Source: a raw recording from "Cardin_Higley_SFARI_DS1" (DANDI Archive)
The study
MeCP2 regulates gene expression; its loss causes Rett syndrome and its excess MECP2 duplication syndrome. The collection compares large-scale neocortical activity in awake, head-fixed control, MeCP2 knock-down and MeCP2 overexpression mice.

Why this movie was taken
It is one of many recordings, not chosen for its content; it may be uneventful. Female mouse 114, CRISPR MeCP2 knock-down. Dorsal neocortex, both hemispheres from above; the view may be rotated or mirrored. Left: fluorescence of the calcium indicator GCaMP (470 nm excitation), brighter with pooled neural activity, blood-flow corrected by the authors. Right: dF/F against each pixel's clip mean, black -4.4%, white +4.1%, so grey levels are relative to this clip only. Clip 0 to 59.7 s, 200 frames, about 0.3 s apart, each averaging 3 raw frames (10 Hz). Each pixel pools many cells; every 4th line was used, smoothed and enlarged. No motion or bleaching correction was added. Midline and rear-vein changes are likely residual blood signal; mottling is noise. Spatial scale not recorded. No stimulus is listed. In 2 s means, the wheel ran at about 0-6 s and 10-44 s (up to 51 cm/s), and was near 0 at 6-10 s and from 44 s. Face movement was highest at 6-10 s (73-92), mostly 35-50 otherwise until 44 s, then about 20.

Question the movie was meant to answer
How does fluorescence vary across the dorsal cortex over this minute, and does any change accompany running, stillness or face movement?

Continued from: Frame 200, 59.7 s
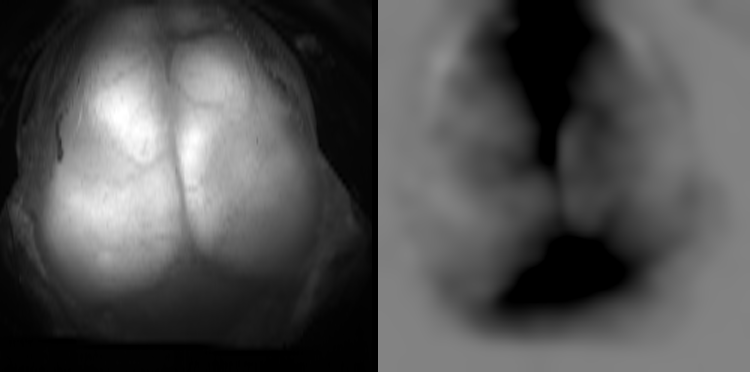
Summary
Cortical neurons admit calcium when they fire, and GCaMP reports it as brightness pooled over many cells. Arousal, movement and sensory input normally modulate that firing, while blood volume alters how much light escapes. Here both hemispheres began modestly raised during running (0 s), while the rear sinuses already surged and collapsed (1.5-5.1 s). About a second after the first stop, cortex began to fall before the veins dimmed (7.2 s) and reached 1.8% below its mean at 8.4 s, with paired central patches, probably limb and trunk somatosensory cortex, standing out at 7.5-8.1 s. It regained half the loss while the mouse was still, rose around running onset (10.8-11.4 s), then dipped by 12.9 s. From 17 to 33 s, cortex rose and fell about every two seconds, together with the midline vein but less closely with the rear sinuses. From 33 to 43 s it stayed above its mean while the rear sinuses were mostly bright. Near 44 s, as running ended and the face quieted, cortex and veins fell together; the same central patches darkened by 44.4 s, before the rear sinuses did. The lower state then fluctuated until 59.7 s. Reduced locomotor drive and arousal probably contributed, with a substantial blood component.

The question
Partly. Fluorescence varies mostly in broad, nearly symmetrical swings across both hemispheres, with the largest changes over the midline vein and rear sinuses. The clearest behavioural association is lower cortex after each stop: about 1.2% below the clip mean at 7.5-10.5 s and after 45 s, against roughly 0.5% above during running. Running does not fix the level, since cortex dips to 1% below its mean at 28.5 s and stays raised at 33-43 s. Face movement was highest in the first still period and lowest in the second, so it does not predict the cortical level. Another clip of this mouse, another knock-down and a control mouse also show lower cortex after stopping; in the control, stillness before its run was near the mean. The pattern is therefore not specific to MeCP2 loss. Two stops, 2 s behaviour means and residual blood signal prevent a firm neural estimate.

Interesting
1. Paired central patches darken about 1% more than their surroundings after both stops (7.5-8.1 s and from 44.1 s), although the rear sinuses are bright after the first and turn dark only later after the second. Similar patches are bright in running and dark after stopping in the control clip, and in other walking mice somatosensory cortex was the area most activated [PMC10120783]. Loss of sensory drive from the limbs is a moderately likely cause; capillary blood remains possible. Many stops with finely timed limb video, bilateral electrophysiology and a calcium-insensitive fluorophore control would test it.

2. Rear sinuses reverse within 0.3-0.6 s (1.5-1.8, 13.8-14.4 and 33.3-33.9 s), faster than local neurovascular dilation usually builds. Sideways displacement of the front and middle of the brain stays below about a tenth of a percent of the field, too small to make swings of up to 10%. Venous pressure, tilt or movement in depth are better candidates, and breathing or strides too fast for the frame rate could add slower apparent swings. I am fairly confident that these pulses are not mainly neural, but unsure which mechanism acts. Full-rate images, body video and abdominal muscle recordings could separate them.

3. The large veins take opposite states in the two still periods: rear sinuses bright at 6-10 s, veins dark from 45 s. Most dural vessels narrow during locomotion in other mice [PMC4181491], so refilling could explain the second, but it does not explain the first, when the face was very active. The difference is clear; its cause is uncertain. Imaging labelled plasma across many run-rest transitions, with reflectance, would measure vessel diameter and blood volume.

